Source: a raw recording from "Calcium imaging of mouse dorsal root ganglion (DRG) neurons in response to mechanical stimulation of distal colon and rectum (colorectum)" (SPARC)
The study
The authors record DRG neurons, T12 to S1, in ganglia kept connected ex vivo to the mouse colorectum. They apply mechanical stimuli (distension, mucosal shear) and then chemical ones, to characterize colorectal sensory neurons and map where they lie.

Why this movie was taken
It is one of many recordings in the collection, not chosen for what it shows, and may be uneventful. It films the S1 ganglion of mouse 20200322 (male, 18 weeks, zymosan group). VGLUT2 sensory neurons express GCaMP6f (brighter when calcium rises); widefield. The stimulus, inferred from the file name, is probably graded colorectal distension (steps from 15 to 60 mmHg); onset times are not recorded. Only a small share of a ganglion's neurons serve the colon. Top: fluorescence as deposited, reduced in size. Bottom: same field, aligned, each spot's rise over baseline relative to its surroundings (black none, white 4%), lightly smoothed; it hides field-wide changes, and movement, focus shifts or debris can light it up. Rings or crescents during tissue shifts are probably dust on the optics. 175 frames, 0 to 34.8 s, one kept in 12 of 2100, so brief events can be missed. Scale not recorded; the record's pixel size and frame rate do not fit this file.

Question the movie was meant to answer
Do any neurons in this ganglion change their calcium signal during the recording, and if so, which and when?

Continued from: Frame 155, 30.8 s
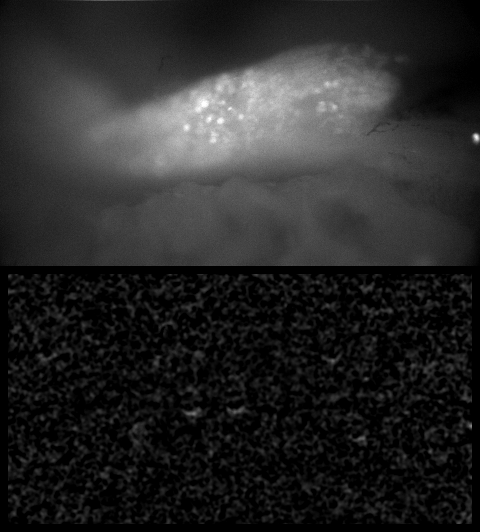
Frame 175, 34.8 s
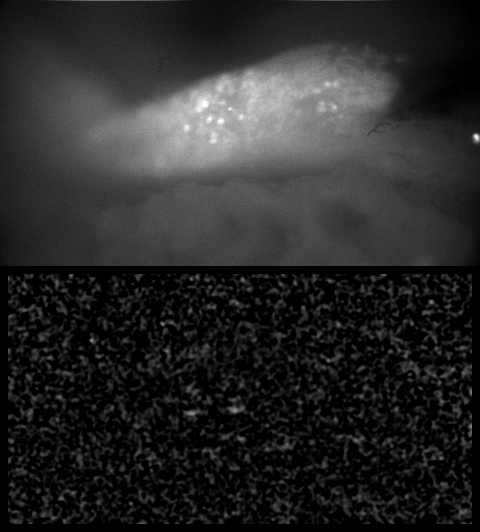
The neuron near the tapered end of the S1 ganglion stays active or slow to recover: its calcium is still about 6 to 6.5% above rest at 34.8 s, down only about a tenth from its plateau. It cannot be told from noise in the rise map at the end because that map's baseline is set near this level. Four to five seconds after the probable release of the colon, continuing discharge or very slow calcium clearance must be holding it up.

The small neuron below the bright cluster is quiet until about 33.2 s and probably fires weakly again, with a soma-sized rise of about 3% at 34.2 and 34.6 s. No pull on the tissue accompanies it, so this activity looks spontaneous.

The bright cluster and blunt-end somata keep their brightness. The sharp arcs outside the upper margin at 32.8 to 33.4 s follow the loose fibre, so they reflect movement; the other crescents remain dust-like.

Overall, one neuron rises at 5.0 s and stays raised to the end, a second fires in bursts, strongest at 28.8 s, and a third probably fires once near 9.2 to 10.2 s. The tissue jumps suggest four 5 s stretches, but without pressure records colonic drive remains unproven.

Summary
The S1 ganglion holds sensory neurons whose peripheral axons partly reach the colorectum. Stretch opens mechanically gated channels in their endings, spikes can invade the soma, calcium enters, and GCaMP6f brightens. Most neurons in view stay quiet, including the bright cluster and the blunt-end group, but two change clearly and a third probably does. A blurred neuron near the tapered end's lower margin is flat until 4.6 s, rises from 5.0 s to 7.5% above rest at 6.2 s, sags to 3% by 10.2 s, rises again at 12.0 s and 15.4 s, then holds near 7% and is still above 6% at 34.8 s. A small, sharp neuron below the bright cluster fires in brief bursts, strongest at 28.8 s.

The tissue is pulled at 5.4, 12.0, 18.4 and 24.8 s and shifts again about 5 s after each pull. This is probably the colon being distended four times. The rise map's baseline lies above the first neuron's resting level, so it hides much of that response.

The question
Yes. The first neuron begins to rise before the tissue visibly moves. With the tissue back at its starting position at about 20 to 22 s, the cell is plainly brighter than at 0 to 4.6 s, and its spot travels with the tissue. It is already a faint rounded soma at rest, so it is not a dust shadow that left. A focus change is unlikely, since the blurred soma beside it does not brighten, but it is not excluded. The second neuron flickers at one fixed place in the tissue at 5.6 to 7.4, 9.8, 21.4 to 24.2, 26.2 to 29.6 and 34.2 to 34.6 s; at 28.8 s it peaks while the tissue is still. A third small spot, on the cluster's tapered side, probably fires from 9.2 to 10.2 s. All three places also light up in a separate shear recording of this ganglion. Stimulus times are not recorded, so the colonic drive is inferred.

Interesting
1. The pulls recur every 6.4 to 6.6 s, with a return shift 5 s after each. Published distension in this preparation used four 5 s steps, with nifedipine in the bath [PMC6513768], and in this ganglion's shear recording the tissue barely moves. Colon contraction or pump pulsation is therefore less likely than the stimulus itself. Confidence: fairly high. Test: record pressure alongside.

2. The first neuron rises at the first and second pulls, adapts partly during the first, then stays raised through the gaps and for 5 s after the last. It could be a low-threshold, slowly adapting muscular afferent, perhaps sensitized by zymosan, with after-discharge or slow calcium clearance. Its spot is about three times as wide as the sharp somata, so it may be a deep cell or several neighbours. Confidence: high for the time course, low for its cause. Test: longer recording, confocal imaging, and conduction block in the nerve after the last step.

3. The second neuron fires most in the last stretch, but little or not at all in the second, and again at 34 s when nothing pulls. It may be stretch-driven, spontaneously active, or both. Confidence: high that it fires, low for why. Test: repeat the steps many times and compare bursts inside and outside them.

